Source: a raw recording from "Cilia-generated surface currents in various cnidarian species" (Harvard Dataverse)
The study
The authors filmed live cnidarians of many groups (corals, anemones, octocorals, jellyfish and others) after applying fluorescent beads, to trace any water movement along the body surface and compare species. There are usually three specimens or colonies per species, with no recorded treatments or controls.

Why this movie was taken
It is one recording of that survey, colony #2 of Pseudoplexaura sp., a gorgonian octocoral whose branches bear retractile eight-tentacled polyps. A concentrated suspension of 63-75 µm beads was applied at an unrecorded time. This is magnified colour video under red fluorescence lighting. Beads are bright dots, clumps or clouds, or discs when out of focus, and glow makes them look larger than they are. Cilia are not labelled and no tissue stain is recorded. Orientation and µm/pixel are unknown; other objects may be substrate, dish or tools. The 300 frames are 0.1668 s apart, from 49.0 to 98.9 s of a 164 s video, taking 29.97 frames/s as real time; one frame in five was kept and the excerpt chosen for a steady view. Beads can also move by sinking, leftover flow or the animal's own movements, and can stick in mucus; whole-view shifts and focus or brightness changes can come from the camera or operator.

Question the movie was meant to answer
Do beads move along the surface of this colony, and if so where, in which direction and how steadily?

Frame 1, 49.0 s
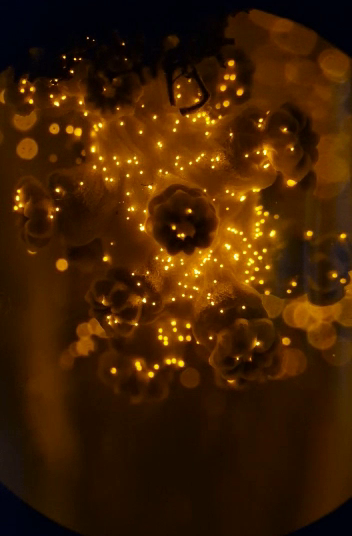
This is a branch of a gorgonian colony, in which many small polyps share a common living tissue, the coenenchyme. In octocorals generally, each polyp has eight tentacles around a mouth, and internal canals link the polyps' gut cavities. The coenenchyme is stiffened by calcareous sclerites, and the grainy patches at some polyp bases are probably these. Pseudoplexaura also houses symbiotic algae, which may be why the polyps look dark against the glowing tissue between them.

Cnidarian epidermis often carries cilia and mucus, which can together move particles for cleaning or feeding. The beads test whether this colony's surface does so. Cilia are unlabelled, so any transport must be inferred from bead paths, and sinking, leftover flow and polyp movement are rival explanations.

The polyps now appear mostly drawn in: the central one is a compact, scalloped rosette, and its neighbours are rounded, lobed knobs rather than open crowns of long tentacles. Beads are densest on the coenenchyme between polyps, especially beside the central one, while a few sit on the folded crowns, some near where the mouth should be. That pattern could reflect settling, mucus trapping or earlier transport, and a single frame cannot tell these apart.

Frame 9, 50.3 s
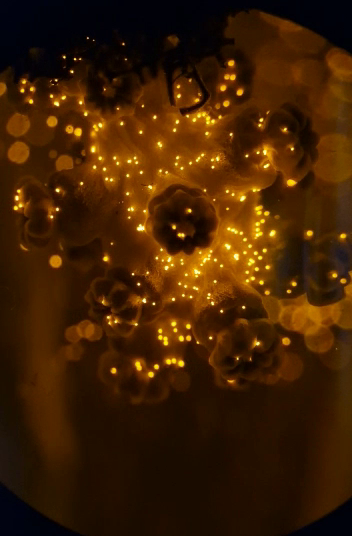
Most of the colony's exposed surface is not visibly carrying beads over this 1.3 s. On the coenenchyme and the drawn-in polyps, nearly all the sharp beads stay within about 1% of the central polyp's width of where they were, including those over its folded crown. They are probably resting on the tissue or held in mucus. The exception is just beyond that polyp's left margin: a clump of beads there spreads from an upright to a wider form, and a small bead farther out shifts toward the polyp by about 3% of its width. Their still neighbours rule out an image shift, so water or mucus is moving locally, though its driver cannot be seen.

The water around the branch is also moving. Blurred beads beyond the left-hand polyps drift away from the branch by roughly a tenth of the central polyp's width, and one emerges from behind the tissue. Tissue cuts across some of these discs, so they lie behind the colony, out of focus. Leftover flow probably explains their drift better than surface transport. The polyps show no clear opening or contraction that could drive it.

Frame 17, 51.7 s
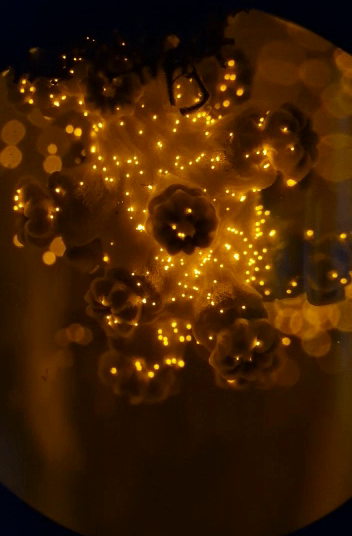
The colony's surface still holds most of its beads while the water behind it keeps moving. Coenenchyme beads keep their spacing, and those on the central polyp's infolded crown are not drawn toward or away from the mouth region. Mucus adhesion or simple resting would both explain this. Beside that polyp's left margin, however, the small bead shifts toward the polyp by another 3% of its width, and one bead now pokes out from the widened clump. This patch is therefore being stirred, while the tissue around it is not.

Behind the left-hand polyps, blurred beads continue outward fairly steadily, by about a tenth of the central polyp's width. One comes further out from behind a polyp while another slips partly behind tissue higher up. Some drift slightly toward the lower end of the view and others toward the upper, and neighbours differ in speed. That variety does not fit sinking alone, and probably reflects residual, uneven flow past the branch. The polyps stay drawn in and do not visibly pulse, so polyp movement is an unlikely driver.

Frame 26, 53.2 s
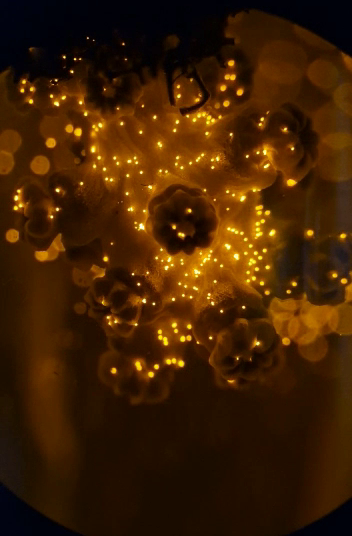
A bead is now carried to the central polyp's edge. The small bead beyond its left margin speeds up, covers about a tenth of the polyp's width within the interval, at up to 7% per second, and reaches the edge of the clump there, while a second bead stands out from the clump's outer side. Coenenchyme beads a few bead-widths away do not move, so this is local flow close to the surface and not sinking, which would not run bead-by-bead in opposite directions. The rest of the surface still holds its beads, those over the infolded crown included, and all visible polyps stay drawn in.

The water behind the branch keeps delivering new beads from behind the colony. At the left-hand polyp, a bead that was partly hidden is now clear of the tissue margin, and fresh blurred beads appear in the gap above the lower-left polyp, their outlines cut by tissue. Neighbours again move at different rates. On the far side, blurred beads near the upper right polyp drift outward, while those below the right-hand polyp shift inward. These opposed directions fit uneven or circulating flow better than one uniform current, though depth cannot be judged.

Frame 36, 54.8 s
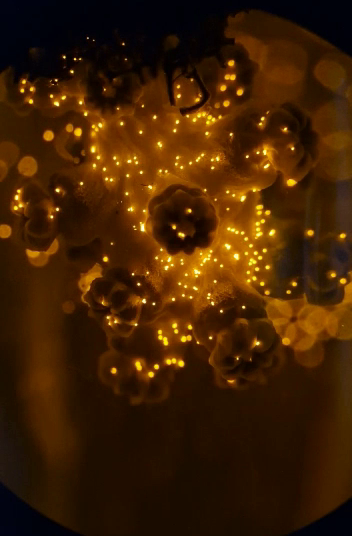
The water beside the central polyp's left margin both brings beads in and takes them away. The bead that reached the clump merges into it, while two others separate from the clump's outer side and move away from the polyp, each by about 4-5% of its width; the clump itself narrows to an upright form. Inflow and outflow a few bead-widths apart suggest a small near-surface eddy, driven either by shear from the surrounding water or by cilia, which are unlabelled. The rest of the coenenchyme keeps its beads in place, as does the folded crown.

Behind the tissue, water keeps carrying beads. Beyond the left-hand polyps they move outward, the fastest by nearly a fifth of the central polyp's width, while those below the right-hand polyp continue inward.

Scalloped rims now stand out on the lower-left polyp and one near the top, and a curved edge appears on a small knob at upper left. The polyps are probably not opening: blurred beads passing behind them backlight their folded margins, while their lobes hold position. Polyp movement therefore remains an unlikely driver of the flow.

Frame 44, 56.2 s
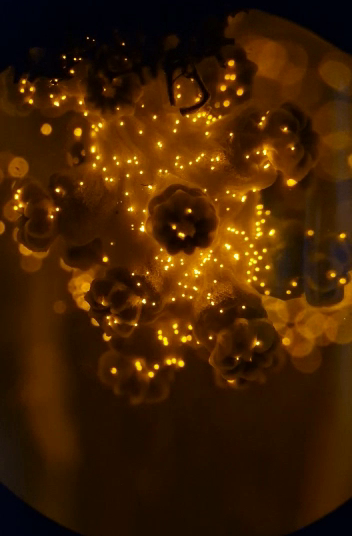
The two beads released from the clump at the central polyp's left margin keep moving away from the polyp, one by about 4% of its width and the other by about 2%, bending slightly toward the top of the view. Their paths are starting to separate, so they are being carried by water more than dragged together in one mucus sheet. Elsewhere the colony holds its surface beads: the surrounding coenenchyme beads keep their spacing, and those over the infolded crown have not shifted among its lobes.

The polyps stay drawn in, and the tissue edges now support the backlighting explanation. The bright crescent beside the upper-left knob shrinks and fades as the bead behind it passes out of view, while a new one appears along the small knob above the lower-left polyp as beads spread outward there. The knobs themselves do not change shape. Behind the left-hand polyps, blurred beads still drift outward by up to about an eighth of the central polyp's width, and those below the right-hand polyp still edge inward, consistent with uneven leftover flow.

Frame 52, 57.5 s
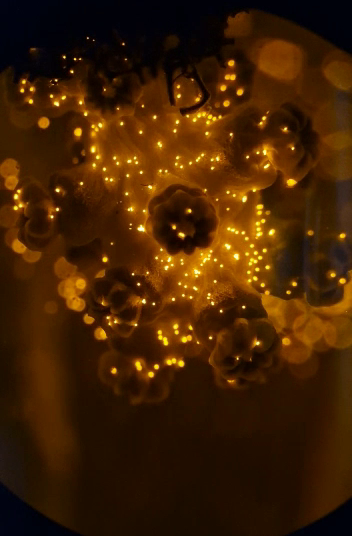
The eddy beside the central polyp's left margin keeps the two released beads moving. One heads outward and the other outward and toward the top of the view, each by about 3% of the polyp's width, so the gap between them widens. The clump they left swings from upright toward a wide form again. Other coenenchyme beads keep their spacing, and those over the infolded crown stay among the same lobes, so resting or mucus adhesion still explains them best.

Behind the drawn-in polyps, water keeps sweeping beads out from the colony's shadow. A disc that was only a sliver beside the leftmost polyp is now almost clear of it, and the cluster by the lower-left polyp has moved outward by more than a tenth of the central polyp's width. A new sliver of light appears between that polyp and the small knob above it, while both hold their shape. Above, another blurred bead drifts slowly outward and toward the base of the view. These movements suit leftover flow past the branch.

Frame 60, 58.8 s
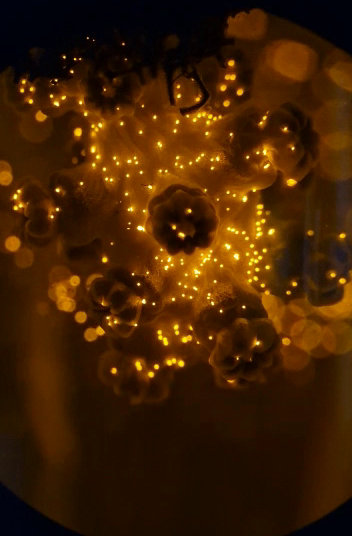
The two beads adrift beside the central polyp's left margin now part clearly. One continues straight outward, by about 4% of the polyp's width, and the other turns toward the top of the view, by about 2-3%, so the outflow from the margin seems to split. The clump stays wide. Elsewhere the coenenchyme beads and those over the infolded crown hold their places, and resting or mucus adhesion remains the better reading there. A thin dark sliver shows beside a bead above the polyp's upper-left margin, but the bead does not move; the sliver is probably debris or a tiny animal.

Water behind the drawn-in polyps is still flowing. Left-hand blurred beads move outward by about an eighth of the central polyp's width, and a widening crescent shows another emerging behind the lower-left polyp, whose lobes hold shape. Beads below the right-hand polyp creep inward, whereas those beyond the upper right polyp drift outward by up to a sixth. These opposing drifts fit sheared or circulating leftover flow better than a simple cross-flow.

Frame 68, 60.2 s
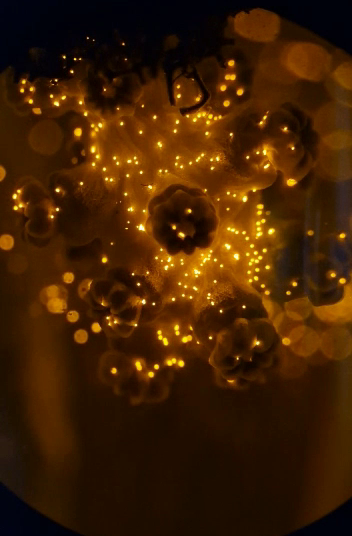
The eddy beside the central polyp's left margin keeps working: its two outer beads drift on slowly, by 1-2% of the polyp's width, one outward and one toward the top of the view, and at the end of the interval a further bead begins to stand out from the clump. Beads among the infolded lobes and on most of the surrounding coenenchyme keep their spacing, so the stirring is confined to this patch at this speed.

Water behind the branch is moving in several directions at once. Beads beyond the upper right polyp drift outward by up to a quarter of the central polyp's width, faster than the left-hand ones, which still move outward by about an eighth. One broad disc beneath the upper-left polyps instead moves inward and toward the base of the view, while a brighter neighbour slips partly behind tissue. These opposing paths strengthen the case for sheared or circulating flow there.

The lower-left polyp stays drawn in as beads emerge behind its rim. Small dark specks become visible against these discs; the one at the rim barely moves, so it is probably debris or fine tissue backlit by the passing bead, not polyp activity.

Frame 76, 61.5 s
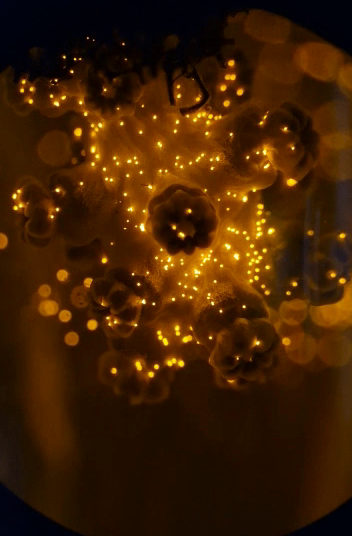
The colony's surface is not as still as any single second suggests. After 12.5 s, beads on the coenenchyme to the right of the central polyp have crept away from it, a few by 4-8% of its width, and several between the lower polyps have crept toward the base of the view by up to 9%. Their upper neighbours have barely moved, so this is slow local creep, by sliding on a sloping surface, mucus movement or weak flow. Beside the central polyp's left margin, another bead leaves the clump and moves outward, as the clump narrows to upright. Beads between the folded lobes hold their places.

Water behind the branch keeps its sheared or circulating pattern. Left-hand beads drift outward by up to about an eighth of the central polyp's width, and an overlapping group separates, which suggests that its members lie at different depths or in different currents. The broad disc beneath the upper-left polyps continues inward and toward the base by about a fifth, while beads beyond the upper right polyp still drift outward. At the lower-left polyp, another disc clears the unmoving rim.

Fine dark marks appear within two left-hand discs and then vanish as these beads continue outward. They are probably debris or threads between bead and viewer, visible only while backlit.

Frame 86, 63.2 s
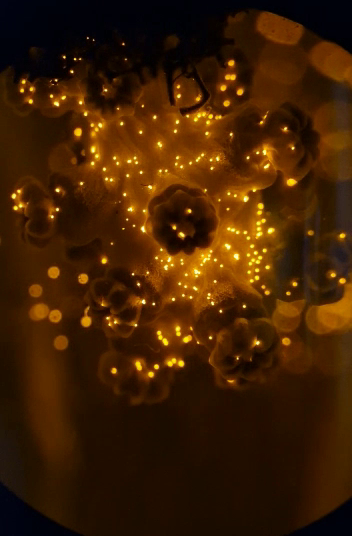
Three beads are now travelling around the central polyp's left margin, each in its own direction. The earliest moves toward the top of the view, the second straight outward and the newest outward and slightly upward, each by about 2-4% of the polyp's width, while nearby coenenchyme beads do not move. Such divergence fits an eddying near-surface current and does not fit a single sliding mucus sheet. Beads among the infolded lobes keep their spacing, so no movement toward a mouth is detectable.

Water behind the branch continues its uneven drift. Left-hand beads move outward at a nearly steady pace, by about an eighth of the central polyp's width, and those beyond the upper right polyp by about a sixth. The broad disc beneath the upper-left polyps still travels inward and toward the base, dimming as it slips behind tissue, which keeps sheared or circulating flow the better reading. One faint disc beside the lower-left polyp fades almost in place, perhaps moving out of focus or into the colony's shadow.

Late in the interval, a curved sliver brightens at that polyp's rim. Its lobes stay folded, so this is probably another bead emerging behind the edge rather than an extending tentacle.

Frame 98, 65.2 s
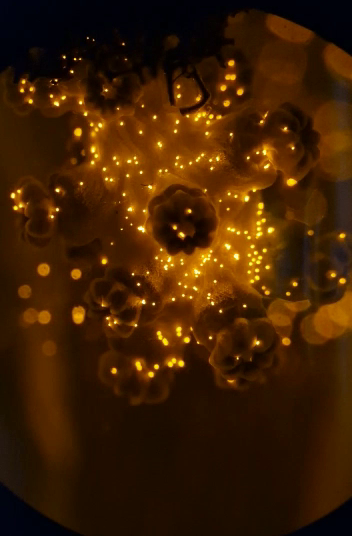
The three beads beyond the central polyp's left margin keep moving, by about 3-5% of its width. Two head outward and the earliest released climbs toward the top of the view. Because they move in different directions past unmoving neighbours, neither image shift nor tissue movement explains them; water is turning there. The clump at the margin swings wide again. Beads among the infolded lobes and across most of the coenenchyme keep their places, over about 16 s, apart from the slow creep to the right of that polyp and between the lower polyps.

Water behind the branch confirms the last note's guess: the sliver at the lower-left polyp's rim was a bead, which has now emerged and overlaps its neighbour while the lobes stay folded. Left-hand beads move outward by about a tenth to a sixth of the central polyp's width, fanning slightly apart. The broad disc behind the upper-left knob has disappeared after its inward course, probably hidden by tissue. Another broad disc emerges outward below the upper right polyp, while discs below the right-hand polyp still move inward. These opposing paths keep sheared or circulating leftover flow the best explanation for the drift behind the colony.

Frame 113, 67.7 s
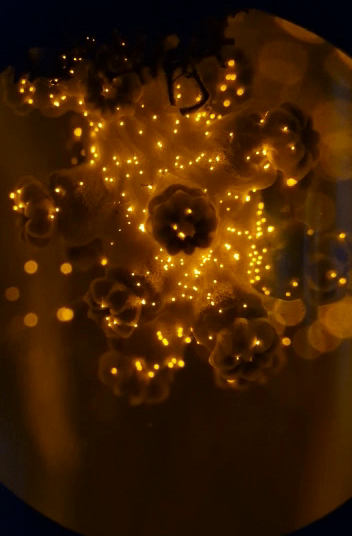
The bead that left the clump first has reached the top of its path and begins to turn back toward the central polyp, while the two behind it still move outward, by about 3-4% of the polyp's width. A path that bends right round is hard to explain by sinking or by a mucus sheet creeping one way; a small near-surface eddy fits. Cilia could drive it, or shear from the water outside. The rest of the coenenchyme holds most of its beads, now over about 18.7 s, and those among the infolded lobes do not move toward or away from the mouth region.

Water behind the drawn-in polyps carries the left-hand beads outward by about a fifth of the central polyp's width, the upper ones tilting toward the top of the view and the lower ones toward the base. This spreading does not fit uniform sinking. Two faint discs fade without crossing tissue, probably by leaving the lit or focal depth. Another disc dims below the upper right polyp, while some beneath the right-hand polyp still move inward, consistent with sheared leftover flow.

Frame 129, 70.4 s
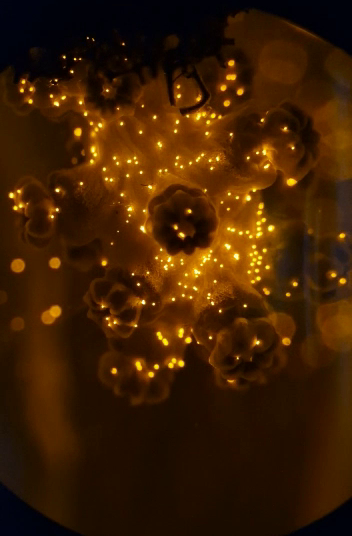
The turning bead beside the central polyp's left margin now crosses back toward the polyp along the top of its path, by about 3% of the polyp's width. The bead released after it climbs along the same course it took earlier, and the outermost bead creeps outward and toward the base of the view, by about 2-3%, while close neighbours stay put. Two beads following one curved route in turn point to a standing eddy more than to chance slippage. The colony still holds most other surface beads, and those among the infolded lobes move neither toward nor away from the mouth region.

Water behind the drawn-in polyps carries left-hand beads outward by about a fifth of that width, still fanning apart. One overlapping pair separates, so its members probably occupy different currents or depths. A dark speck hardly moves as this pair passes, which supports foreground debris, perhaps on a mucus thread. A broad disc below the right-hand polyp moves mainly toward the base and slightly inward; the tissue edge it had backlit dims without visible contraction.

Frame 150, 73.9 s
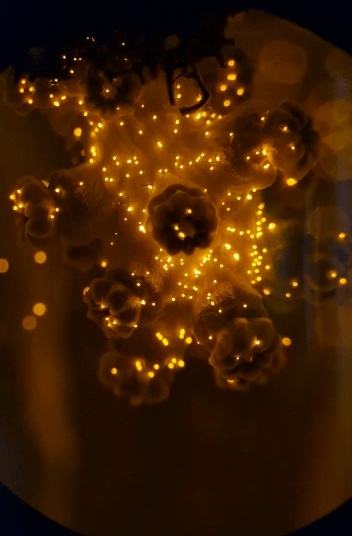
The eddy beside the central polyp has carried a bead right round a loop. The first bead to leave the clump now sweeps back to the polyp's margin, covering about a fifth of the polyp's width and peaking near 8% per second at about 72 s, several times faster than its outward leg. It reaches the clump's edge some 23 s after it left. Sinking cannot produce a closed loop, and the polyp does not pulse. In a stony coral, beating cilia make near-surface vortices that disappear when the cilia are stopped (PMC7200650), so ciliary driving is plausible here, although shear from outside water could also turn an eddy. A second bead is climbing the same route, and the outermost one creeps outward and toward the base of the view by about 5%. Beads among the infolded lobes hold still.

Water behind the drawn-in polyps carries left-hand beads outward by about a fifth to a quarter of that width, and the overlapping pair is now fully apart. Late on, bright slivers appear at the lower-left polyp's rim and beside the left-hand polyp. Because the lobes stay folded, these are probably more beads emerging from behind tissue. The broad disc beside the lower-right polyp has disappeared, perhaps behind it, consistent with its earlier slight inward drift.

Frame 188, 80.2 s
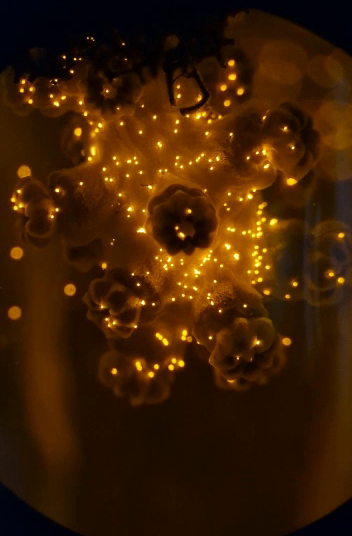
The loop beside the central polyp closes and its next bead follows. The returned bead merges into the clump at about 75 s, and the one behind it reaches the top of the same path and starts back toward the polyp. The outermost bead takes another course, moving toward the base of the view by about a tenth of the polyp's width and closing on its unmoving neighbour. The clump swings from upright to wide, probably as its beads circulate in the same current. Water leaving the margin thus seems to split, some turning back above and some bending toward the base.

Beads between the lower polyps and to the right of the central polyp keep creeping outward, by up to about 5%. Beads on the right-hand polyp shift inward together by about 3%, so the polyp may be moving slightly beneath them.

Behind the folded polyps, water carries left-hand beads outward by up to a third of the central polyp's width, still fanning. Both slivers prove to be beads: one clears the lower-left rim, and the other emerges above the left-hand polyp, supporting continued leftover flow.

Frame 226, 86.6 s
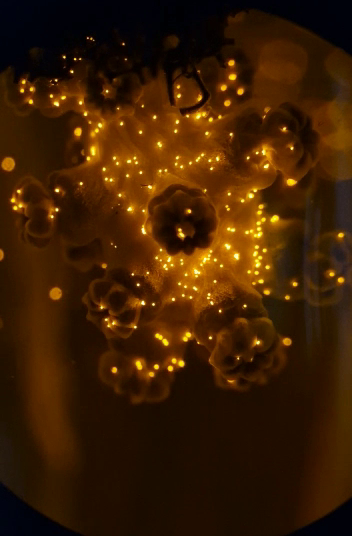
A second bead completes the loop beside the central polyp. It sweeps back across about a fifth of the polyp's width, peaking near 7% per second at about 83 s, and joins the clump about 25 s after leaving it. The eddy therefore keeps its pace while the blurred beads behind the branch slow, which favours a driver at the colony's surface, perhaps cilia, over dying leftover flow. The clump swings back upright as the bead arrives. The outermost bead passes its nearly fixed neighbour and continues toward the base of the view, by about a tenth of the polyp's width.

Over the infolded crown, a bead beside the pale central patch dims and vanishes at about 82 s. About 4 s later a bead appears at that patch's edge and moves within a second to the neighbouring pair. It is probably the same bead slipping under a fold and out again, but its hidden path is unseen.

The right-hand polyp's inward shift does not continue, and the others stay folded. Behind them, left-hand beads drift outward by about a fifth to a quarter of that width. The lowest fades at the edge of view, and no new ones visibly emerge there. Above, a blurred bead comes out from behind a fold of the upper right polyp.

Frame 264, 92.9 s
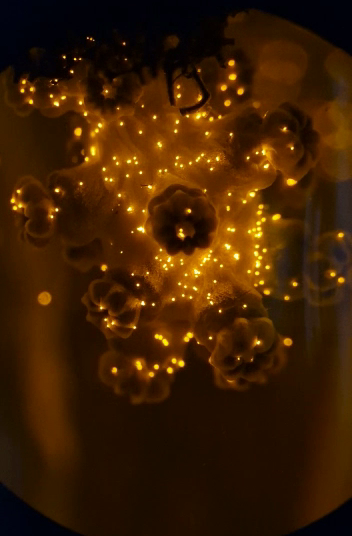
The current beside the central polyp's left margin releases another bead. The clump swings from upright to wide, then at about 92 s a bead separates outward from its tip, at up to 4% of the polyp's width per second, about as fast as beads released some 37 s earlier. The older outer bead now bends inward while continuing toward the base of the view, moving about an eighth of the polyp's width past its fixed neighbour. Its turn is opposite to that of the two beads that looped back above, so the outflow from the margin probably feeds a pair of counter-turning eddies. Ciliary driving is plausible but unproven. The rest of the upper coenenchyme holds its beads, and the polyps stay folded.

The blurred bead beside the upper right polyp drifts inward across its folds, so the water close to the branch moves on that side too.

Behind the tissue, a broad disc newly emerges at the left-hand polyp, drifts outward and fades. The remaining left-hand bead covers only about a sixth of the central polyp's width in 6.3 s, roughly a third of the speed of beads there early on. This slowing supports dying leftover flow behind the branch, although different beads may lie at different depths.

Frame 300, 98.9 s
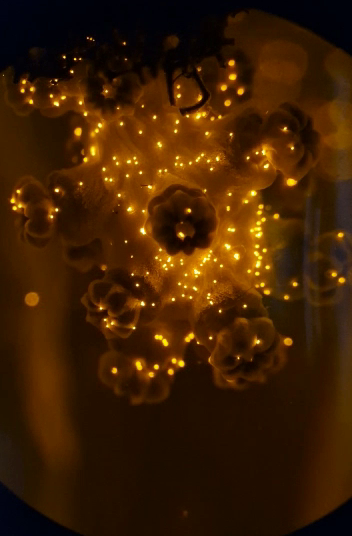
The water close to the colony's surface is still turning beside the central polyp. The newly shed bead moves outward and toward the base by about a sixth of the polyp's width, while the older bead curves inward by a similar distance, both at about 3% per second. Beads leave the margin about as fast as they did near the start, although the left-hand disc behind the branch keeps its slow drift; a locally driven current, perhaps ciliary, fits this better than decaying flow, but is not proven. The clump swings back upright and stays at the margin.

Over the central crown, a small bead edges away from its neighbours across the pale central patch, moves faster in the last two seconds and dims sharply at the patch's far edge, about a tenth of the polyp's width in all. It has probably slipped under a fold; ingestion cannot be shown, and the folded polyp does not visibly contract.

After 50 s, most upper coenenchyme beads still hold, while those right of the central polyp have crept outward into a row. A faint object crossing quickly near the lower edge, perhaps a drifting bead or swimmer, is unrelated to the surface.

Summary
This gorgonian colony kept its polyps drawn in, and no colony-wide bead stream crossed its shared tissue between 49.0 and 98.9 s. Most beads on the upper coenenchyme stayed put, through simple resting or mucus adhesion.

Two kinds of surface movement broke this stillness. Beside the central polyp's left margin, water turned in a small eddy throughout. Beads left a clump there, curved outward and toward the top of the view, then swept back; two made the full circuit, in about 25 s each, and a third bead was carried in near the start. Two others bent toward the base instead. Elsewhere, beads crept slowly outward: right of the central polyp they gathered gradually, over the whole 50 s, into a row along one line, and between the lower polyps they moved toward the base by up to a third of the central polyp's width. The lower-left polyp also leaned by about 6% of that width, carrying its beads.

Behind the branch, blurred beads drifted steadily in opposing directions. They thinned out, and the left-hand ones slowed to roughly a third of their early speed, as expected of decaying leftover flow.

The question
Yes, some beads move along or close to the surface, but locally and in no single direction. The clearest flow is the eddy left of the central polyp: beads run in toward the polyp at 7-8% of its width per second (52.7, 72 and 82.7 s) and leave at 2-4% per second. Its pace did not fall as the water behind slowed, which favours a local driver. Cilia are plausible, since they make near-surface vortices in a stony coral (PMC7200650), but they are unlabelled here and different depths were compared. The slow creep is mostly away from the central polyp: of about 160 bead spots followed for 20 s or more, about a third moved over 3% of its width, most of them outward. Two other recordings of this genus also show outward creep, strong in colony 3 and limited to the lower edges in colony 1. Sliding down a curved surface could cause that as well as flow, because the view's orientation is unknown. The steady drift of blurred beads lies behind the tissue, so it is not surface transport.

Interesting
1. The eddy returns beads to the central polyp's margin, which would bring particles past the same tissue repeatedly and mix the water there. I am confident of the loops, and unsure of the driver. Stopping the cilia, or filming a fixed branch in the same water, would test it. Side-view imaging would show whether two counter-turning eddies share one outflow.

2. The coenenchyme gathers beads into a row and small groups. Mucus strands, surface troughs, gravity or converging flow could do this. I am confident of the gradual regrouping, but not of its cause. Turning the branch over and staining mucus would separate these.

3. Over the folded central crown, a bead vanishes at about 82 s, a bead appears close by 4 s later, and it crosses the pale central patch and dims at 98.9 s. It may be slipping in and out of folds near the mouth. That it is one bead is likely but unproven, and ingestion is a guess. Focus stacks and dissection for internal beads could decide.

